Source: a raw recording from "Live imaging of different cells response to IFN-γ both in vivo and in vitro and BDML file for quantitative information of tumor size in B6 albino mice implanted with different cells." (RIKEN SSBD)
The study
Mouse tumour lines carry an interferon sensing probe. Here, IFN-γ-responsive GAS elements drive an mCherry-Akaluc luciferase fusion in BrafV600E melanoma cells implanted under the skin of B6 albino mice. Knockouts are in the implanted cells, not the hosts.

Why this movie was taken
It is the day 6 session of a cohort imaged on successive days to compare reporter light between tumour genotypes; the days are not independent replicates. Anaesthetised mice lie in two rows of six. Upper row: parental (left), Gnaq-/- (right); lower row: Ifngr1-/- (IFN-γ receptor; left), Gnaq-/- Ifngr1-/- (right). Sides are inferred, probably three positions each. Left panel: lit reference image, where strong luminescence can show. Right panel: luminescence, black-red-yellow-white, square-root scale, baseline-subtracted, lightly smoothed, fixed contrast. 108 frames 30 s apart, 0 to 53.5 min; frames 11-17 are black fillers for a pause (4.5 to 8.4 min). Substrate (AkaLumine-HCl, 100 µL, 5 mM) was injected intraperitoneally at about 5 min, inferred to be in the pause. Light depends on substrate supply and on tumour size and depth, so changes within the session mainly reflect substrate, not new transcription. Nominal scale 500 µm per pixel, unverified.

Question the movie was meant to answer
Where and when does luminescence appear around substrate injection, and does it differ between positions and genotypes?

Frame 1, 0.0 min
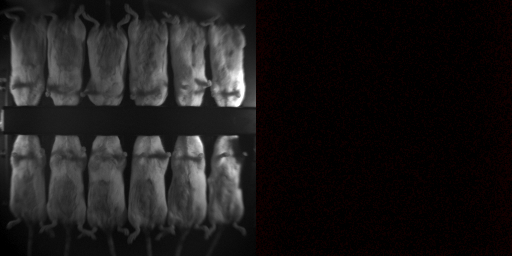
Each mouse carries an implanted melanoma that acts as a sensor of IFN-γ made by its host. From other work, T cells and NK cells infiltrating a tumour release IFN-γ, which binds the IFNGR1/IFNGR2 receptor on tumour cells. JAK1 and JAK2 then phosphorylate STAT1, whose dimers bind GAS elements and here drive mCherry-Akaluc. Akaluc emits red to near-infrared light, which crosses skin well, but only when AkaLumine reaches the cells along with ATP and oxygen.

Ifngr1-/- tumour cells should be deaf to IFN-γ even though their hosts can still make it, so any light from them would point to leaky or IFN-γ-independent reporter activity. The Gnaq-/- tumours ask whether the G protein subunit Gαq modulates the response, and the double knockout asks whether any such effect needs the receptor.

The twelve anaesthetised animals lie with heads toward the central bar, and no site on any of them glows above background. Substrate has not yet been given, so this darkness is expected in every genotype: the enzyme may already have accumulated over the six days, but it has no fuel. The frame therefore sets a baseline and says nothing yet about IFN-γ signalling. Baseline subtraction would also hide any faint steady glow left from earlier sessions.

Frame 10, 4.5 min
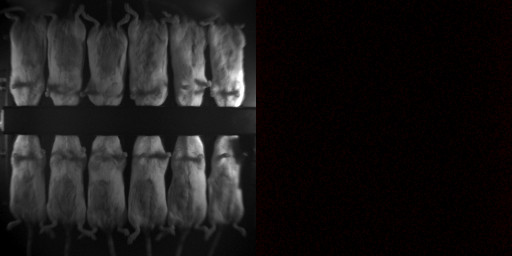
The tumours stay dark in all four genotype groups through the last frames before substrate, with no site rising above the noise on any animal. Akaluc makes light only by oxidising AkaLumine after activating it with ATP, so even tumour cells that have built up the enzyme in response to IFN-γ would remain silent here. Because a steady glow would be subtracted away, the useful finding is the absence of any upward drift: neither leftover substrate nor animal autoluminescence is producing a detectable rise.

The mice hold their positions under anaesthesia, so light that appears later can be assigned to the same animals. The parental and Ifngr1-/- tumours look alike at this stage, but that is no evidence of equal IFN-γ signalling, since without fuel the reporter cannot reveal a difference. The comparison can begin only once AkaLumine has been absorbed from the peritoneum and carried by blood to the tumours.

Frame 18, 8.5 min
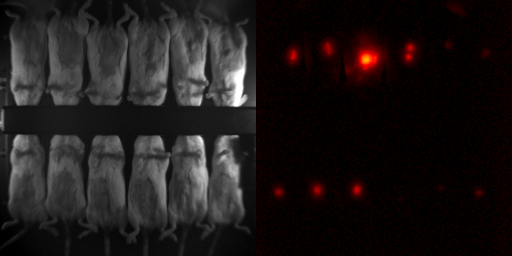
AkaLumine has now reached the tumours: within the pause, dark sites became discrete foci on the rear half of the back, and the slightly shifted postures fit handling for injection. Akaluc must already have been present, since a few minutes is too short to make so much new enzyme. How fast light rose was not recorded.

All three parental tumours shine. The third gives roughly ten times the light of either neighbour, with small secondary spots beside its core and a halo across the trunk, probably because tissue scatters the strong light. One Gnaq-/- position shows two adjacent foci, perhaps separate viable nodules, and outshines the two weaker parental tumours; the other two Gnaq-/- tumours are at least twenty times fainter. All three Ifngr1-/- tumours also glow clearly, which suggests leaky or receptor-independent reporter activity. The double-knockout tumours range from weak to barely detectable.

The five faintest tumours all lack Gnaq, but the bright two-focus animal breaks that pattern. Reduced Gαq signalling could contribute, but smaller tumours, poorer perfusion or later injection could produce the same pattern while substrate is still arriving.

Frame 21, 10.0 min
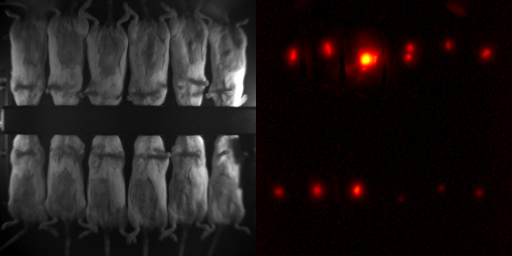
AkaLumine is still arriving, and every tumour brightens over these 90 s, but at very different rates. The two Gnaq-/- tumours that were faint rise most, about eightfold in the middle animal and fifteenfold in the outermost, which now gives about half the light of its two-focus neighbour. Ninety seconds is too short for IFN-γ to drive so much new Akaluc, so these cells probably already held the enzyme and were waiting for substrate. Later injection, slower peritoneal uptake or poorer tumour perfusion could explain the lag.

The parental tumours gain 60% or more and the third Ifngr1-/- tumour nearly triples. Even the slowest, the two-focus Gnaq-/- and first Ifngr1-/- tumours, gain about a third, so no tumour is at a plateau. The first two double knockouts roughly triple from almost nothing, yet that group remains weakest.

The split by Gnaq status noted at 8.5 min therefore now looks partly a delivery effect. The low double-knockout light could reflect less reporter, smaller tumours or continuing delay; only later levels can help separate delay from the others.

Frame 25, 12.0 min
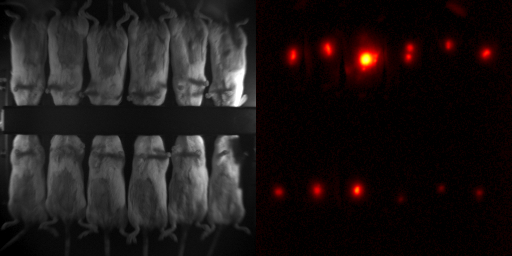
AkaLumine delivery is still raising light output in every tumour, though more slowly than before. The middle and outermost Gnaq-/- tumours both nearly double in these 2 min, so their catch-up continues, and the outermost now approaches its two-focus neighbour. The second parental tumour gains about half, the first parental and third Ifngr1-/- tumours about a third, and the brightest parental tumour about a fifth.

From other work, AkaLumine half-saturates firefly luciferase, the parent of Akaluc, at only about 2 µM (PMC4911627). As substrate approaches saturation, output should therefore depend increasingly on active enzyme, and hence on viable cell number and reporter expression per cell. The first two double-knockout tumours gain about 60%, so delay is still part of their weakness, but from so low a start they remain far below the rest. All three Ifngr1-/- tumours still glow clearly, so receptor loss alone has not silenced the reporter. The square-root scale understates true differences in light between tumours, and flattens their rises.

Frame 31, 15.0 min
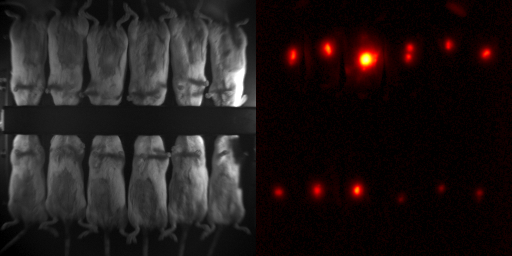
AkaLumine is still accumulating in most tumours, because light keeps rising, though each minute now adds less. The second parental, middle Gnaq-/- and first two double-knockout tumours gain about half over these 3 min, and the first parental tumour about a fifth. The brightest parental, Ifngr1-/- and third double-knockout tumours gain roughly 10 to 20%. The outermost Gnaq-/- tumour is the first to level off, so substrate supply there probably already matches consumption and clearance. A plateau need not mean that Akaluc is saturated, because uptake and blood flow can also cap the light.

About 10 min after the inferred injection, the double-knockout tumours are filling but remain the weakest, each still well below the dimmest Ifngr1-/- tumour. Delay therefore contributes to their weakness, while small tumours, poor perfusion or less reporter must be considered for the rest. The outermost Gnaq-/- tumour now gives about three quarters of the light of the first parental one, so the early split by Gnaq status has narrowed where the receptor is intact; one exceptional parental animal exaggerates what remains.

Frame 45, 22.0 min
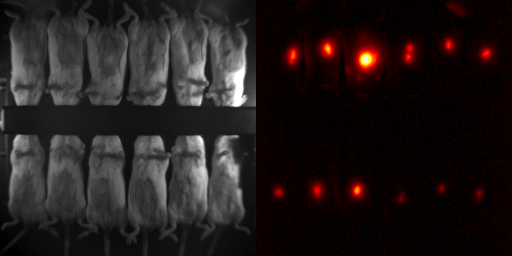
The tumours no longer follow one course: AkaLumine supply still exceeds loss in most animals but has begun to fall behind in one. Over these 7 min the parental tumours gain 20 to 40%, the middle Gnaq-/- tumour over 40%, the third Ifngr1-/- tumour about a fifth, and the double knockouts 20 to 60%. The two-focus Gnaq-/- and first Ifngr1-/- tumours hold near a plateau. The outermost Gnaq-/- tumour, which rose fastest, dims by about 10%, as expected if that animal absorbed its dose quickly and is now clearing it. Such drift about 17 min after the inferred injection fits peritoneal uptake and tissue loading better than new reporter synthesis.

Receptor loss still goes with less light in both backgrounds. Ifngr1-/- tumours are generally dimmer than parental ones, though their third outshines the first parental tumour, and double knockouts remain below Gnaq-/- tumours. IFN-γ signalling may therefore add to a receptor-independent baseline. The double knockouts stay roughly tenfold below the other groups even while filling, so delay alone is unlikely, but without tumour size or perfusion measurements, reduced expression per cell remains a guess.

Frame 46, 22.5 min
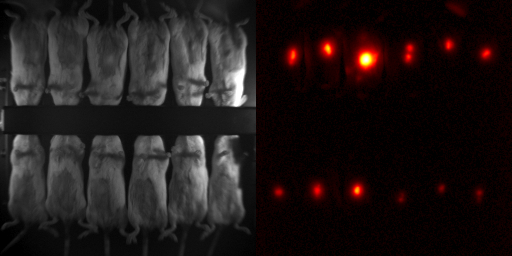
The tumours show no clear change in light output over these 30 s: every focus keeps its brightness and outline within flicker, and the order holds, from the third parental tumour down to the three weak double knockouts. One such step cannot show whether AkaLumine supply balances its loss, because the slow rise of most tumours and the slow decline of the outermost Gnaq-/- tumour each amount to about 1% or less in this time. The mice also hold their postures, so neither a shift in tumour depth nor a change in body position is disturbing the comparison.

This stability fits a pool of Akaluc made before the session, but it cannot show whether enzyme amount or substrate supply sets each tumour's level. The persistent glow of the Ifngr1-/- tumours still argues for some receptor-independent reporter activity.

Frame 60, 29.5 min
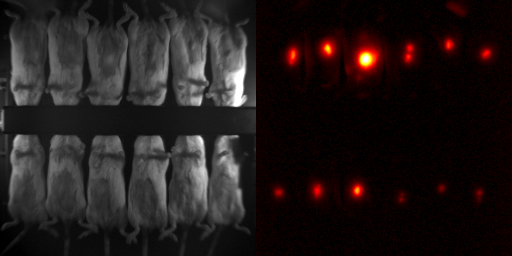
The tumours' time courses now separate clearly about 25 min after the inferred injection. AkaLumine supply, probably from a peritoneal depot that is still emptying, still outpaces loss in the parental tumours, which gain about 8 to 10%, and in the middle Gnaq-/- tumour, which gains about 14%. The brightest parental tumour makes most of its gain between about 25 and 26 min, in core and halo together, then levels off; its centre reaches the top of the display, so its peak is slightly underestimated. That means more light from the same tumour, not tumour growth. The outermost Gnaq-/- tumour moves the other way, losing another 13%, and the middle Gnaq-/- tumour overtakes it, so clearance already dominates there.

The two-focus Gnaq-/- and the Ifngr1-/- tumours change little. The first double-knockout tumour gains about 20% and now shows two small foci, because its fainter part has been gaining faster than its brighter part; one region may load substrate later than the other. Even so, another 7 min of supply has not lifted that group toward the Gnaq-/- tumours, so slow delivery explains its weakness even less well. Fewer viable cells, poor perfusion or less reporter per cell all remain possible.

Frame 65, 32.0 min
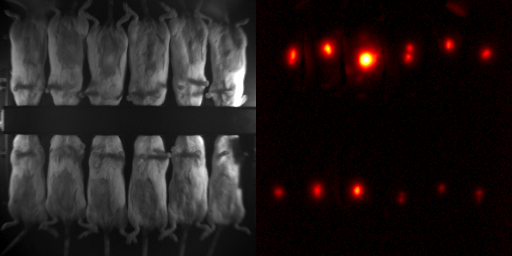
The brightest parental tumour has passed its peak: it loses about 5% over these 2.5 min, more than its small frame-to-frame variation, and its core and halo fall together. The outermost Gnaq-/- tumour continues its decline by a similar fraction. About 27 min after the inferred injection, AkaLumine supply is therefore probably falling behind oxidation by Akaluc and clearance in these animals. The other two parental tumours hold near their maxima, and the remaining tumours drift too little for one short interval to be decisive.

The first double-knockout tumour keeps its faint double outline, so that shape is not random noise, but whether it reflects separate nodules or uneven overlying tissue is unknown. Its light also rises by over a third and falls back within this interval. Such a swing is too quick for enzyme turnover and probably reflects breathing or small movements of the tissue above it. Its group remains the weakest and the Ifngr1-/- tumours still glow. The interval shows that tumours turn over at different times, but does not separate reporter per cell from viable tumour mass or perfusion.

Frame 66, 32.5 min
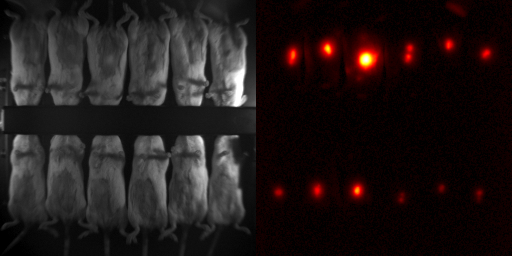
Most tumours barely change their light output over these 30 s. The brightest parental and outermost Gnaq-/- tumours each lose about 2%, in line with the decline already under way, so AkaLumine is probably running down in those animals about 27 min after the inferred injection. The middle Gnaq-/- tumour drops by about a tenth, but it had climbed by a similar amount over the preceding minute or two. That short swing is too fast for loss of enzyme and more likely reflects breathing, slight movement or local blood flow.

The third double-knockout tumour keeps its two-lobed outline, with the same balance between its lobes, so this is not evidence that a new nodule has appeared. The mice show no clear shift in posture. The interval supports a stable pool of active Akaluc but adds nothing to the genotype comparison.

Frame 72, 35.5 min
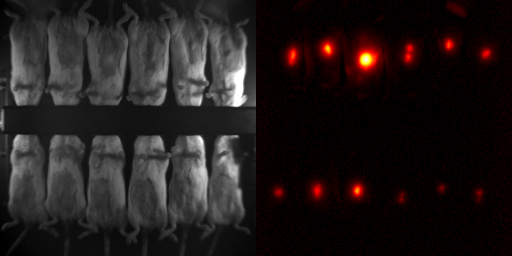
The parental tumours are now fading together: all three lose about a tenth of their light in these 3 min. The outermost Gnaq-/- and second double-knockout tumours decline by about 6 to 9%, and the first and third Ifngr1-/- tumours by about 5%. About 30 min after the inferred injection, AkaLumine reaching these cells probably no longer keeps up with what Akaluc oxidises and the body clears. From other work, AkaLumine has a serum half-life of about 40 min after intraperitoneal injection (PMC4911627), so a decline at this stage is plausible. Lost Akaluc would have to disappear within minutes to do the same.

The two-focus Gnaq-/-, second Ifngr1-/- and first and third double-knockout tumours hold within their flicker, so the fade is not a fall in camera sensitivity. The third double-knockout tumour keeps its two-lobed outline, but separate nodules and uneven overlying tissue remain equally possible. All three double knockouts are still the weakest, and the Ifngr1-/- tumours still glow. Because tumours are fading unequally, the size of the group differences now depends on when they are read.

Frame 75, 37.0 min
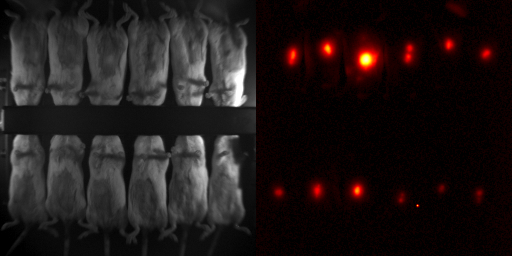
The fade continues through these 90 s: the brightest parental, second parental and outermost Gnaq-/- tumours each lose about 5%, while the other foci vary only within flicker. About 32 min after the inferred injection, AkaLumine supply to the fading tumours therefore probably falls short of oxidation by Akaluc and clearance from the body.

The double knockouts remain weakest and gain no new tumour focus. The sharp point beside the first of them appears only at 37.0 min and lacks the soft halo that tissue scattering gives light from beneath skin, so it is almost certainly a cosmic-ray or detector hit rather than a metastasis or a burst of reporter activity. New Akaluc could not build up that abruptly within 30 s either. The Ifngr1-/- tumours keep their glow, so the genotype comparison stands as before.

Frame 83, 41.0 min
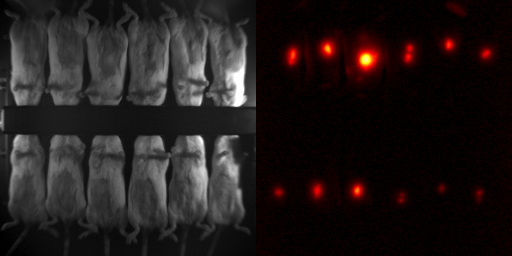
The tumours keep fading at unequal rates. Over these 4 min the brightest parental tumour loses about 12%, core and halo alike. The two-focus and outermost Gnaq-/-, third Ifngr1-/- and second double-knockout tumours lose about 7 to 8%, and the first Ifngr1-/- tumour about 5%. The first two parental tumours pause after their earlier drop, and the middle Gnaq-/-, second Ifngr1-/- and other double-knockout tumours hold within flicker. About 36 min after the inferred injection, AkaLumine washout is therefore probably under way in some animals of every genotype group, which points to the animals' substrate handling rather than to tumour genotype.

The sharp point beside the first double-knockout tumour is gone 30 s after it appeared, which confirms a detector hit, because neither a metastasis nor a pool of Akaluc would vanish so fast. The double knockouts remain weakest and the Ifngr1-/- tumours still glow, so the genotype comparison is unchanged.

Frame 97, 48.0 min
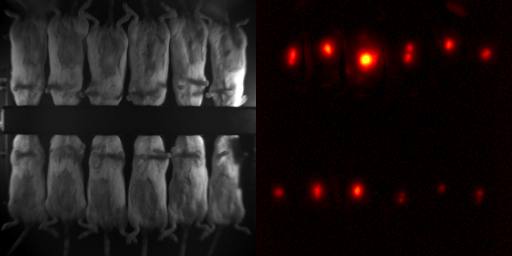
The tumours are well into their decline, with AkaLumine supply probably falling behind oxidation by Akaluc and clearance from the body. Over these 7 min the brightest parental tumour loses nearly a fifth of its light, the other two parental tumours 11 to 15%, the outermost Gnaq-/- and second double-knockout tumours about 13 to 15%, and the third Ifngr1-/- tumour about a tenth. The two-focus Gnaq-/- tumour and the first two Ifngr1-/- tumours lose 5 to 8%. The middle Gnaq-/- tumour alone shows no net loss, so its substrate is probably still being replenished.

A fade about 43 min after the inferred injection fits a peritoneal depot running down. Reduced blood flow or cooling under long anaesthesia could contribute, but neither was measured. Falling IFN-γ signalling is a less likely cause, since Akaluc already made would have to be lost within minutes. The mice hold their postures. The third parental tumour is still brightest, the double knockouts are still weakest and the Ifngr1-/- tumours still glow, but the outermost Gnaq-/- tumour now gives only about half the light of the middle one, so order within a group depends on timing.

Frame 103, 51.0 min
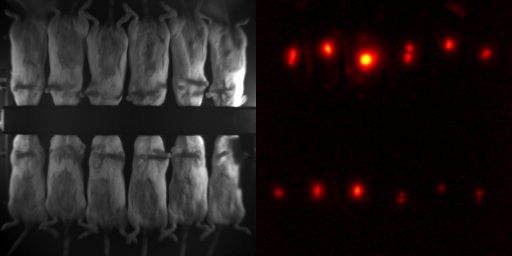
The decline continues over these 3 min. The brightest parental tumour loses about 7% of its light, and the outermost Gnaq-/- and second double-knockout tumours about 6% each, steadily rather than in one step. The remaining foci change by amounts close to their own flicker. About 46 min after the inferred injection, AkaLumine supply to the fading tumours therefore probably still falls short of oxidation by Akaluc and clearance. At this pace the brightest tumour would halve in roughly half an hour, so this is gradual washout rather than abrupt loss.

The second parental tumour's core looks marginally stronger at 51 min, but the difference is no larger than flicker, so it is not evidence of renewed substrate loading. The mice hold their postures, the double knockouts are still weakest and all Ifngr1-/- tumours still glow. The interval adds nothing new about IFN-γ signalling.

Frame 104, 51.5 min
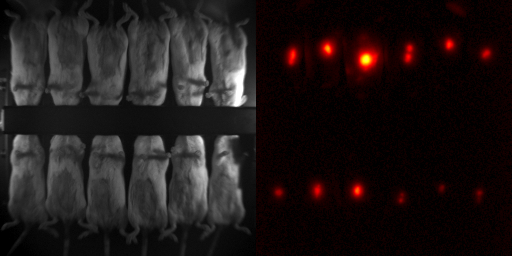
The tumours change little over these 30 s: the foci in the four genotype groups keep their outlines, and most brightness differences lie within flicker. The brightest parental and outermost Gnaq-/- tumours each slip by 1 to 2%, which matches their established fade. About 46 min after the inferred injection, AkaLumine supply to those tumours therefore probably still falls short of oxidation by Akaluc and clearance from the body, but a single step adds little weight to that.

The middle Gnaq-/- mouse's head and ear look slightly different from 51 min and have returned to the position they held at 48 min, so the earlier image probably caught a breath under anaesthesia. Its tumour focus stays in place, so the movement does not affect the comparison. The double knockouts remain weakest and all three Ifngr1-/- tumours still glow. This repeats the case for some receptor-independent reporter activity without separating reporter per cell from viable tumour mass or perfusion.

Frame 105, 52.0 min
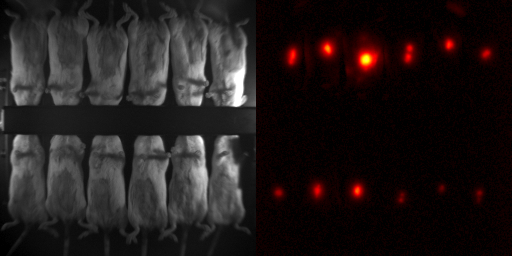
The tumours show no visible change in light output over these 30 s. The brightest parental core and its scattered halo vary only within flicker, and the foci in all four genotype groups keep their outlines. The slow fade of the preceding minutes takes only about 1% per step from the brightest tumour, so a pause this short neither confirms nor contradicts it. It gives no reason to think that AkaLumine supply has recovered about 47 min after the inferred injection.

The middle Gnaq-/- mouse's head and ear stay as they were at 51.5 min, the same resting position as at 48 min, so the different view at 51 min was a passing movement, probably a breath, and not a lasting shift of posture. The double knockouts remain weakest and the Ifngr1-/- tumours still glow, leaving the genotype comparison unchanged.

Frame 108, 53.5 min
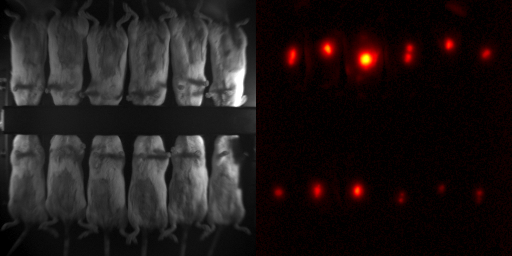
The tumours end the session still fading slowly. Over these 90 s all twelve foci keep their outlines, while the brightest parental and outermost Gnaq-/- tumours each lose about another 3 to 4%. About 48 min after the inferred injection, the brightest parental tumour is down to about half its peak light near 28 min, and the outermost Gnaq-/- tumour to less than half its peak at 15 min. AkaLumine washout is therefore well established in these animals, although the middle Gnaq-/- and first double-knockout tumours have barely declined.

The middle Gnaq-/- mouse's head moves briefly and returns, as it did around 51 min, which fits breathing. Its tumour stays in place.

The late picture, with double knockouts weakest and most Ifngr1-/- tumours below parental ones, is compatible with IFN-γ signalling adding to a receptor-independent baseline. Parental and Ifngr1-/- outputs still overlap, however, with probably three mice per group and one exceptional parental tumour. Without measures of viable tumour mass and perfusion, neither receptor dependence nor a Gαq effect is established.

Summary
Tumour cells that sense host IFN-γ should phosphorylate STAT1, which activates GAS elements and builds up Akaluc. This enzyme makes light only when it has AkaLumine, ATP and oxygen. All tumours were dark until 4.5 min, before substrate. When recording resumed at 8.5 min most glowed, so the enzyme was probably already there; the onset fell inside the pause. Light then rose in every tumour, most steeply in two Gnaq-/- tumours that were first waiting for substrate.

There was no shared plateau. The outermost Gnaq-/- tumour peaked near 15 min and the first Ifngr1-/- tumour near 18 min. Most others peaked between about 25 and 30 min, the middle Gnaq-/- tumour near 40 min, and the first double knockout rose slowly until late. From about 30 min washout spread through most animals. By 53.5 min the brightest parental tumour had fallen to about half its peak, the outermost Gnaq-/- tumour to less than half, and the other parental tumours to about 70%. A serum half-life near 40 min for AkaLumine (PMC4911627) makes falling substrate a likely cause. Tumours that barely faded argue against an instrument drift, and the speed argues against falling IFN-γ signalling.

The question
The movie answers this partly. Where is clear: discrete foci on the rear half of the back, detectable at all twelve positions by 9 min. When is only bracketed between 4.5 and 8.5 min, because the pause hides the onset. Positions clearly differ: the third parental tumour is always brightest, and from 10 min the double knockouts are weakest, about tenfold below the Ifngr1-/- group's middle tumour at 15 min. Other orders change as tumours fill and clear at different times. Genotype differences are only suggestive. Most Ifngr1-/- tumours are dimmer than parental ones, but the third overlaps them. In the July day 6 cohort, with the same inferred layout, the double knockouts are again weakest, yet one Ifngr1-/- tumour outshines every parental one. With about three mice per inferred group and no tumour mass or perfusion data, the movie cannot establish that IFN-γ signalling differs.

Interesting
1. Ifngr1-/- tumours still glow, and double knockouts are far dimmer. The reporter probably has receptor-independent activity, from leakiness or from type I interferon, which also activates STAT1 homodimers (PMC5985295). Gαq loss may lower light without involving IFNGR1, perhaps through tumour growth. I am confident that the double knockouts are weakest but not of the cause. Test with tumour mass, a constitutive second luciferase, and IFN-γ or IFNAR1 blockade.

2. Tumours of one genotype follow different time courses: the outermost Gnaq-/- tumour rose about fifteenfold in 90 s, peaked first and then halved, while the middle one climbed for half an hour and hardly faded. Peritoneal uptake, injection time or perfusion probably differs between animals, so a single reading time would misrank them. Peak or integrated light would be a fairer comparison. Test with intravenous AkaLumine, perfusion imaging and a constitutive reporter.

3. In the first and third double-knockout tumours a second, fainter part fills later: its share of the main focus rises about three- to fivefold between 8.5 and 29.5 min and then holds. The two foci of the first Gnaq-/- tumour fill in step. One part may load substrate later, or separate viable nodules may flank a poorly perfused region. I have moderate confidence in the delay, because the signal is weak, and low confidence in its cause. Test with sectioning for mCherry, vessels and necrosis.

